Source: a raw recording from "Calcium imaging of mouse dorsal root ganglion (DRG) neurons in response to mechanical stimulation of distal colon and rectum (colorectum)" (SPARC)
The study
The authors image mouse dorsal root ganglia (DRG, T12 to S1) still connected to the colorectum ex vivo, in 32–34°C Krebs solution. They test which sensory neurons respond to distension, mucosal shear and chemical stimuli, and in which ganglia they lie.

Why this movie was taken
It is one of many recordings made to survey colorectal afferents ganglion by ganglion; it was not picked for what it shows and may be uneventful. It shows the L1 DRG of mouse 20201006 (saline group; sex and age not given). The file name indicates graded distension, 15 to 60 mmHg; onset times are not recorded. VGLUT2 neurons express GCaMP6f (brighter when calcium rises); only a small share serve the colon. Left: widefield fluorescence, reduced in size. Right: aligned field, each spot's rise over baseline relative to its surroundings (black none, white 6%), lightly smoothed; whole-field changes are hidden, and focus shifts, movement or debris can light it up. Rings or crescents there when tissue shifts are probably dust. One frame in 7 of 1225 is kept (175), so brief events can be missed. No time stamps; complete recordings last about 30–35 s. Scale unknown.

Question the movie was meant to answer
Do any neurons in this ganglion change calcium during colorectal distension, and if so where and when?

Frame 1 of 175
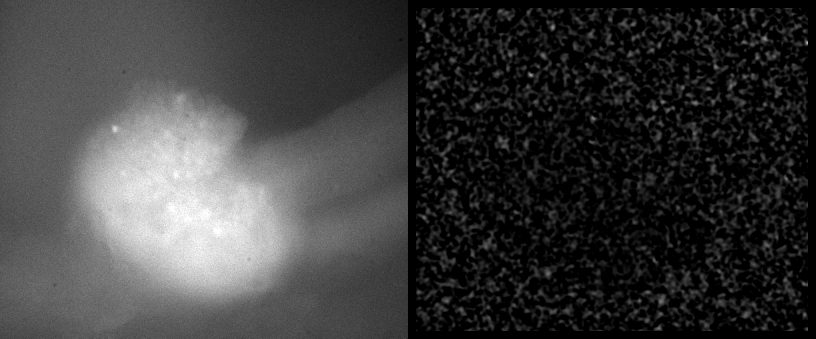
The L1 dorsal root ganglion is a packed cluster of sensory cell bodies, and here it appears to be at rest. Each pseudounipolar neuron sends one axon branch to the periphery and one to the spinal cord. The paler bands leaving one flank of the ganglion are probably its nerve and root. L1 afferents are known to reach the colon mainly through the lumbar splanchnic nerves, but most somata here should serve skin, muscle or other viscera.

When distension stretches the colon wall, mechanically gated channels in the afferent endings should depolarise them. The resulting spikes travel to the ganglion and, on invading a soma, open voltage-gated calcium channels, so GCaMP6f brightens within a fraction of a second and fades more slowly. Graded pressure therefore tests which few somata are stretch-sensitive, and low- and high-threshold cells might join at different pressures.

For now the VGLUT2 neurons give a diffuse resting glow, with a few somata standing out. Those could hold more indicator or more resting calcium, or be unhealthy; steady brightness alone is not firing. The change map is noisy here. A faint patch at the ganglion's margin opposite the nerve, little more than 1% above its surroundings, barely exceeds the speckle, so no neuron can yet be called active.

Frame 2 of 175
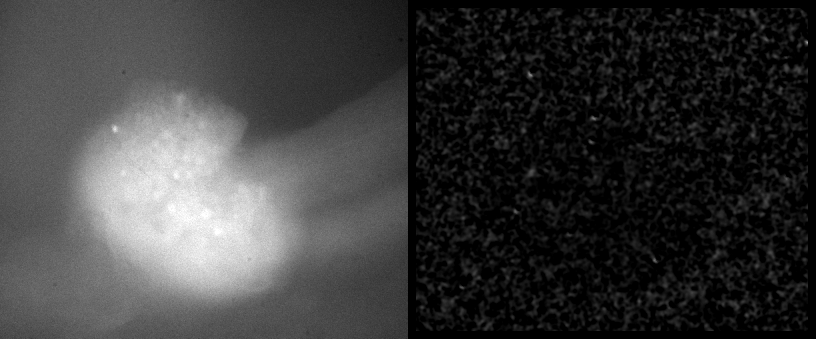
The ganglion is still almost at rest, but one VGLUT2 neuron, a moderately bright soma near the flank opposite the nerve, may already hold slightly raised calcium. A faint spot coincides with it, a little over 1% above its surroundings. It is too weak to call from this frame alone; a real GCaMP6f transient should fill the soma and outlast this frame. The faint patch at the margin in the first frame has already sunk toward the speckle.

The ganglion itself has not moved measurably since the first frame. The tiny marks, at least two of them on fixed dark specks, are therefore dust showing through as the noise falls, and movement is a poor explanation for the spot. The strongest flicker lies largely over nerve and surrounding tissue and looks like noise, so it says nothing about afferent firing.

Either the colon is not yet distended enough to recruit afferents from this ganglion, or most responders are below detection.

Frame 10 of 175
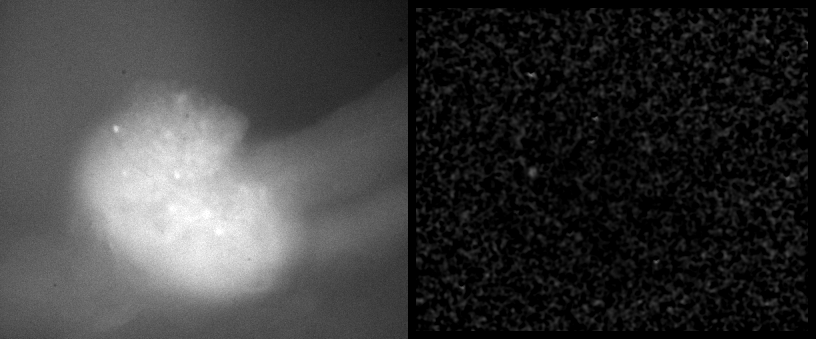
One VGLUT2 neuron, the moderately bright soma near the flank opposite the nerve, is probably undergoing a small calcium rise while the rest of the ganglion stays quiet. Its patch has persisted through this interval, about 1.5 s if the recording is complete. It grew to about 2% above its surroundings some three kept frames ago and has begun to ease. The very bright soma nearby, a separate cell, shows no matching signal, which argues against movement or focus.

The build-up and persistence suggest repeated spikes, each adding calcium faster than pumps and buffers clear it, rather than a single spike.

The ganglion has just been tugged slightly toward its nerve, by well under a soma's width, from about two kept frames ago. A companion recording of this ganglion moves in the same way at the same moment, so this probably marks the first inflation of the colon pulling on the tissue. This neuron was active before that pull and is weakening since, so the first inflation did not start its firing. It may be firing spontaneously or serving another organ. No other soma has clearly joined.

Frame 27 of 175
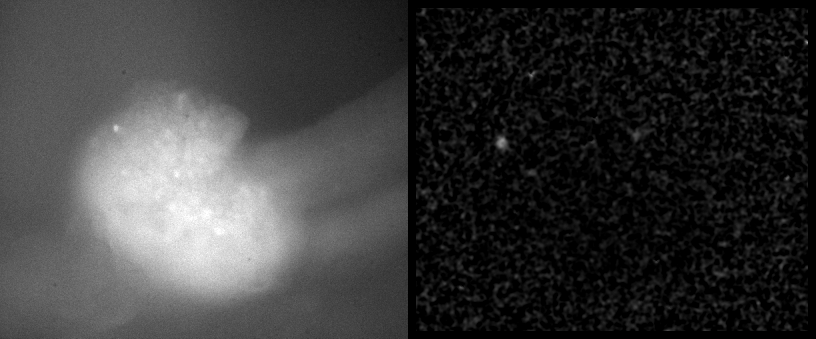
A second VGLUT2 neuron has probably just fired, at the ganglion's margin opposite the nerve. Its soma showed almost nothing three kept frames ago and is now a round, compact patch, the strongest soma-sized rise so far at about 3% above its surroundings. That onset, within roughly half a second if the recording is complete, fits a short burst of spikes opening voltage-gated calcium channels. The very bright soma nearby stays silent and the ganglion has held still in its displaced position throughout, so movement is a poor explanation.

The probable first inflation began about 3 s before this burst. A low-threshold afferent would be expected to fire soon after the stretch, so a simple onset response is unlikely; slow recruitment or spontaneous firing fits better.

The first neuron's signal faded over about 1.5 s, as expected when firing stops and pumps clear calcium. It is faintly back now, perhaps a weak second discharge. A diffuse patch near the notch where the nerve joins has grown slowly; it could be a deeper, blurred soma or edge movement.

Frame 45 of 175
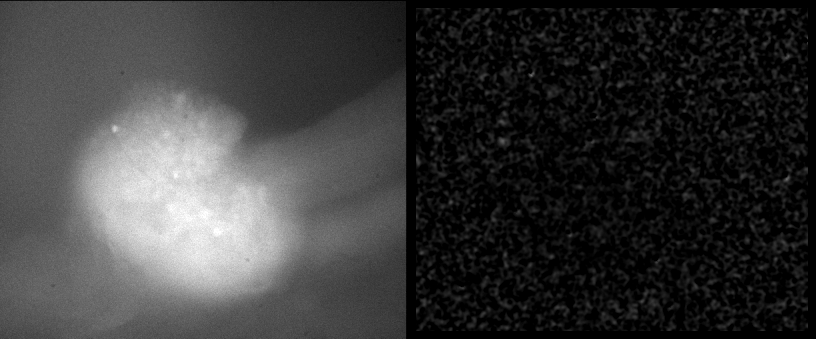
The second VGLUT2 neuron, at the margin opposite the nerve, is probably firing in repeated bursts rather than once. Its soma dimmed gradually over about 1.5 s to a quarter of its peak, brightened again to nearly the same level over about 0.7 s, and is now fading once more. The two peaks are roughly 2 s apart if the recording is complete. Each rise probably reflects a cluster of spikes letting calcium in, and each decline lets pumps and buffers clear it.

The ganglion sprang back toward its resting place about a second into this interval, then was tugged toward the nerve again, this time farther. A companion recording moves at the same moments, so the colon was probably deflated and reinflated at a higher pressure. The second neuron's new rise began during the apparent deflation, a little before the second pull, so the higher pressure did not trigger it. The very bright soma stays flat through both movements.

The first neuron shows no sustained second discharge, and the patch by the notch is faint, so neither is a confirmed responder. Spontaneous bursting fits the second neuron best. Colonic contractions are less likely if the bath held nifedipine, as in an earlier ex vivo colorectum protocol of this kind (PMC6513768).

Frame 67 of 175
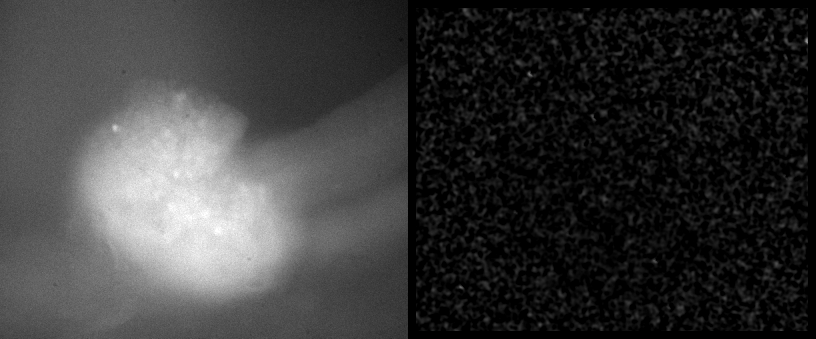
A third VGLUT2 neuron has probably fired briefly near the ganglion's centre, just as the colon seems to have been released from its second inflation. Its soma brightened over roughly half a second to about 2.5% above its surroundings, two to three kept frames ago, and has nearly faded now. The whole transient lasted about a second if the recording is complete. This rise and decay fit a short burst of spikes followed by calcium clearance. It began while the ganglion was still pulled toward the nerve and peaked as it sprang back. Neighbouring bright somata did not change at that release, so simple movement is unlikely. Firing late in the stretch, a response to release or coincidence are all possible.

The second neuron, at the margin opposite the nerve, did not go silent at once. It lingered about 1% above its surroundings for most of this interval and reached background only in the last second. Low-rate firing would explain this better than one burst. It did not rise further while the stretch was held, and the first neuron is quiet. Sustained distension firing is not evident here, although adapting afferents could fall silent during steady stretch.

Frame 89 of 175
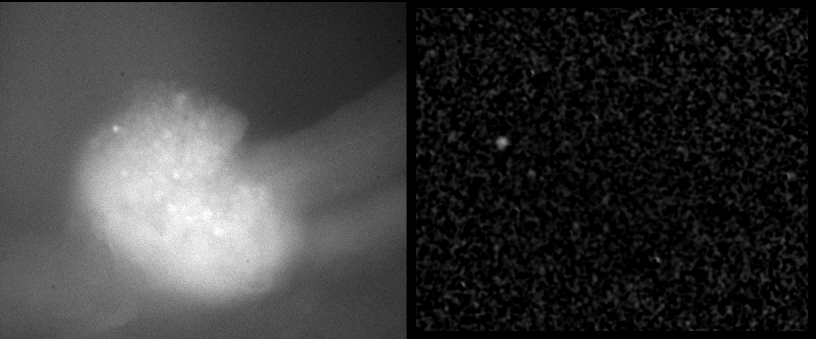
The second VGLUT2 neuron, at the margin opposite the nerve, is probably firing again after about 3-4 s near background, if the recording is complete. A faint patch came first, then the soma brightened over about a second into a compact, round signal of about 3%, now the strongest in the ganglion. This build-up suggests that repeated spikes are adding calcium faster than the cell can clear it.

The ganglion was pulled toward its nerve for a third time, slightly farther than before, about 3 s ago, so the colon was probably inflated to a higher pressure. The second neuron brightened about 2 s into that pull. A slow or high-threshold response is possible, but its earlier burst during an apparent deflation makes irregular spontaneous firing as likely.

Other cells changed weakly. A different soma, deeper and some distance from the central one, rose to about 1.5% for roughly a second around the time of the pull, starting just before it. The first neuron also gained about 1% then, faded, and is rising again with the second. The central neuron fired a second, smaller transient within the last second. The very bright soma stays silent, so movement does not explain these.

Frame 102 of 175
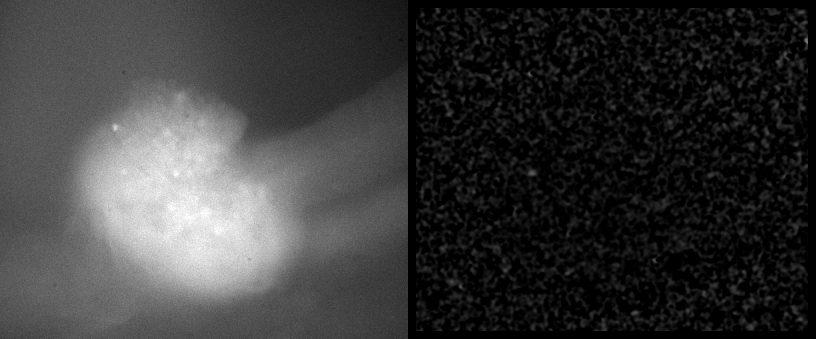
The second VGLUT2 neuron, at the margin opposite the nerve, has probably stopped firing and cleared its calcium. Its soma stayed bright for about another 0.4 s if the recording is complete, then dimmed and reached background within roughly another 1-1.5 s. With spikes no longer opening calcium channels, pumps and buffers would bring calcium down, and GCaMP6f would release it with a short lag. Most of this decline came while the ganglion was still pulled toward its nerve. It sprang back only as the soma reached background, so the end of the apparent inflation did not start the fall.

The first neuron, a moderately bright soma separate from the very bright one, peaked almost together with the second but lost its signal sooner, within about half a second. It has come back in the last half-second, after the apparent deflation and with the second neuron silent. The two cells therefore overlap without sharing one time course, as they might if both followed the pressure. Different thresholds, different target organs or spontaneous firing could explain this. The central neuron's small transient has also gone, so there is no sign of broad recruitment here.

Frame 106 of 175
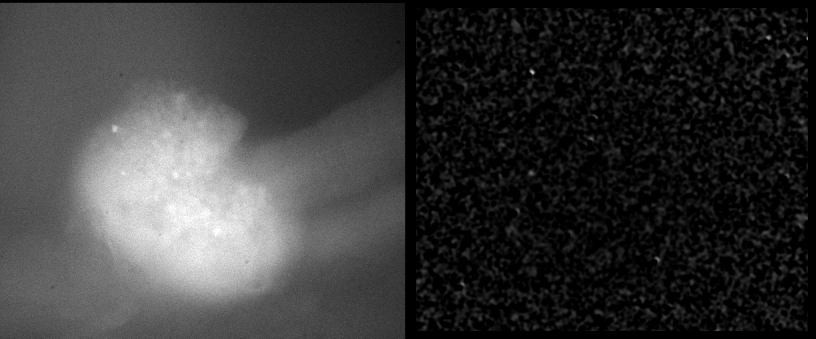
The first VGLUT2 neuron is probably holding a small calcium rise while the second stays almost quiet. Its patch remains on the same soma in every kept frame, about 0.7-0.8 s if the recording is complete. It is slightly fuller early on and a little smaller at the end, without clearly fading. GCaMP6f would report a single spike only weakly and then decline, so low-rate repeated firing that balances calcium clearance fits better, though slow decay from a brief burst is possible.

The ganglion is pulled toward its nerve again in the last frame or two, abruptly, and a companion recording moves at the same moment. The colon has probably just been inflated for the fourth time. The neuron was lit for about a second before this pull and does not jump with it, which argues both against movement and against the new stretch as the trigger. The very bright soma nearby stays silent.

No other soma has clearly joined, so a fast response to this pressure is not yet evident.

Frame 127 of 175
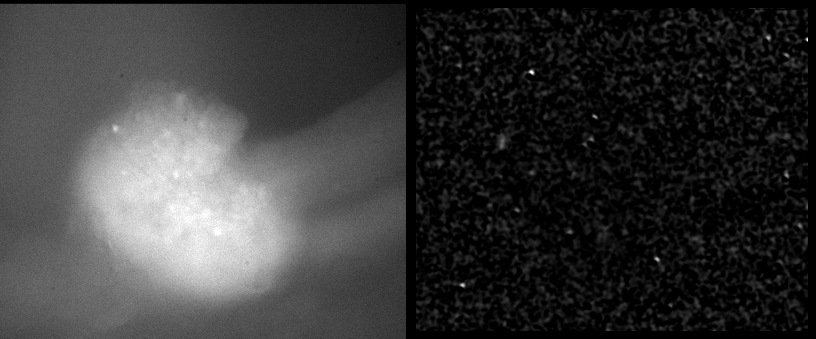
The second VGLUT2 neuron, at the margin opposite the nerve, has probably fired twice more during the fourth and largest pull on the ganglion. Its soma lit up within the first half-second or so if the recording is complete, close to the start of the pull and while the first neuron was still bright, and was back in background within about half a second. After a quiet spell of roughly 2 s its patch has now returned. These rises are weaker than its strongest earlier ones, so probably fewer spikes opened calcium channels each time.

The ganglion has stayed displaced throughout, so the colon is probably still inflated. The first rise could be an onset response that adapted, but no earlier pull produced one, so chance remains likely.

The first neuron faded over about a second, then rose weakly again, to about 1%, together with the second neuron's latest rise. The central neuron fired a small transient in between, its third, lasting about half a second. The very bright soma stays silent although the dust marks are at their strongest. These staggered rises within one pull show no common response to pressure.

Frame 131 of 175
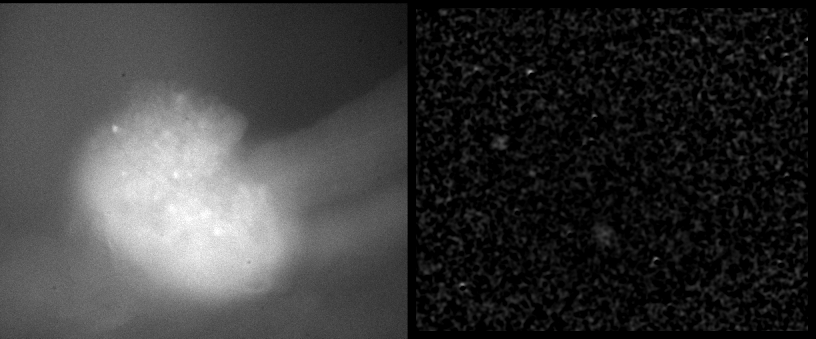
A new VGLUT2 neuron has probably been active deep in the half of the ganglion away from the notch, while the second neuron, at the margin opposite the nerve, stays active. The new signal was faint at the last note, then grew over roughly 0.4-0.5 s, if the recording is complete, into a broad, soft patch that has held since. Repeated spikes adding calcium faster than it is cleared would explain this. The blurred outline suggests a soma below the focal plane, or perhaps more than one cell.

The second neuron peaked about half a second ago and has eased to a steady, weaker level. The first neuron also keeps a rise of about 1%. The ganglion sprang back from the fourth pull one to two frames ago, so the colon has probably just been released. All three patches survive that movement, so it is a poor explanation for them, although a focus change could still affect the diffuse one.

The overlap would fit a shared drive late in distension. These signals, however, started at different moments and outlast the release, so chance overlap fits too.

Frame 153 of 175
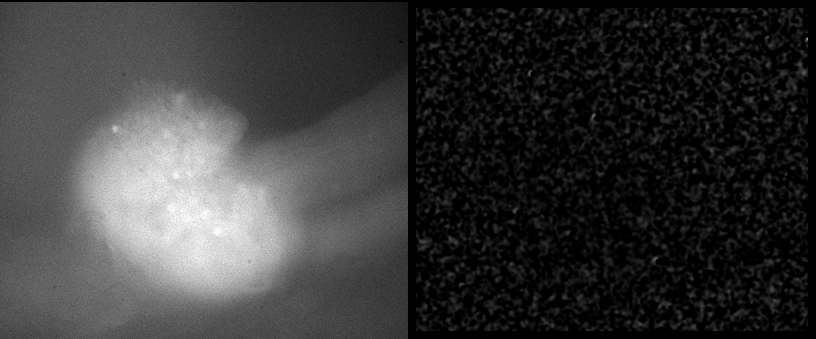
The ganglion has mostly returned to rest after the fourth pull, though the first VGLUT2 neuron has probably fired once more. The second neuron, at the margin opposite the nerve, faded to background within about 0.9 s if the recording is complete. The deep signal became a faint smear and was gone at about the same time or slightly later. A slow fade would fit lingering spikes or a large calcium load in that deeper cell or cells.

The first neuron lost its signal too, then rose again to about 1% for roughly half a second, some 2 s after the ganglion sprang back. No pull on the tissue accompanied this, so no new inflation explains it. The very bright soma did not change with it. After that, no soma shows a clear rise for about 2 s.

The three cells fell quiet within about a second of the apparent release, which could mean that a shared stimulus eased, but chance fits too. With the tissue now nearly still, the probable pressure series seems over; weak or very brief activity could still be missed.

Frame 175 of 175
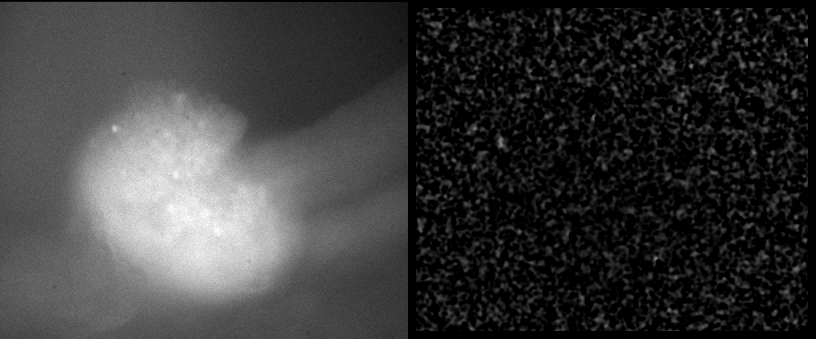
The second VGLUT2 neuron, at the margin opposite the nerve, has probably fired again, with no sign of distension. After roughly another second near background (if the recording is complete), its soma brightened over about 0.7 s, eased a little, and rose again to about 3%, as high as its strongest earlier signals. It then sagged but is still about 2% up in the last frame, so the recording ends before its calcium has cleared. These steps fit successive groups of spikes, each adding calcium faster than pumps remove it.

The ganglion has not been pulled again; it has stayed nearly still since about 5 s before this activity began. The very bright soma stays silent, which again argues against movement. A new inflation is therefore an unlikely trigger, although a delayed after-discharge cannot be excluded. No other neuron clearly joined.

Overall, this neuron shows the best-supported repeated calcium activity. The first and central neurons are weaker cases, and the deeper signals remain candidates. The second neuron was active during apparent inflation, between inflations and well after them. Spontaneous firing or drive from another organ therefore fits better than colonic stretch.

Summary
Stretch of the colon wall should open mechanically gated channels in afferent endings. Spikes that reach the ganglion admit calcium into the soma, so GCaMP6f reports firing. Here most VGLUT2 somata stayed at a steady resting glow, and only a few showed small, local rises of about 1-3%. Times assume a complete 30-35 s recording.

The ganglion was tugged toward its nerve four times, at about 1.5-6, 7.5-12, 14-18.5 and 20-24.5 s, each time slightly farther. A companion recording of this ganglion moves in the same frames. The equal lengths, near 5 s, and rising size match the 5-s steps of 15, 30, 45 and 60 mmHg used in an earlier protocol of this kind (PMC6513768), so these are probably the inflations.

The second neuron, at the margin opposite the nerve, was active at about 5-8.5 s in two bursts with a weak tail, 16-18, 20-21, 23.5-26 and 30-33 s. The first, a moderately bright soma near that flank, rose weakly at 0-3, 5, 13.5-15, 16-17.5, 19-21, 23.5-25.5 and 26.5 s. A central soma fired briefly near 12, 16.5 and 22 s, another soma near 14 s, and a diffuse deep signal appeared around 23-26 s. Repeated bursts followed by calcium clearance probably explain the second neuron.

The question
The movie answers this partly. At least one neuron probably changes calcium: the second one. It is compact and soma-sized in frames 27, 89 and 170, weaker in frame 127, and still raised when the recording ends. Very bright somata nearby stayed flat through every pull, so movement is a poor explanation. The first neuron (frames 6-10 and 100-109) and the central one (frame 64) are weaker cases; the deep signal (frame 131) is only a candidate.

Distension probably did not drive the first two. The second neuron re-brightened between the first two apparent inflations and fired about 5 s after the last one. The first neuron was lit before the first pull. On average neither was detectably brighter during the pulls than outside them. The central neuron's three transients began during the second, third and fourth pulls, but at different delays, so it is only a weak candidate for a higher-threshold stretch response. Step times are inferred from tissue movement, not recorded pressure, and no neuron is shown to innervate the colon.

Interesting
1. The second neuron fires in irregular episodes without following the pulls. In the companion recording the same soma is already strongly active before the first pull. Ongoing spontaneous firing or another target organ could explain this. I am fairly confident of the repeats and moderately confident that pressure does not pace them. Contractions are less likely if nifedipine was in the bath, as in the earlier protocol. Longer unstimulated recordings and cutting the splanchnic nerve would separate these.

2. The first and second neurons lie on the same side of the ganglion and overlap several times, yet overall their signals are no more related than chance. Separate targets or independent spontaneous activity could explain this. Confidence is moderate, because the first signal is weak. Retrograde colonic tracing and repeated distensions, analysed in every frame, would test it.

3. The deep signal near frame 131 is broad and outlasts the fourth pull. It could be one blurred soma or several cells, perhaps coupled through satellite glia. Such coupling is known to increase after colonic inflammation (PMC4602093), so it is less expected in this saline mouse. Confidence is low, since focus may contribute. Confocal or two-photon imaging would resolve the cells, and a gap-junction blocker would test coupling.

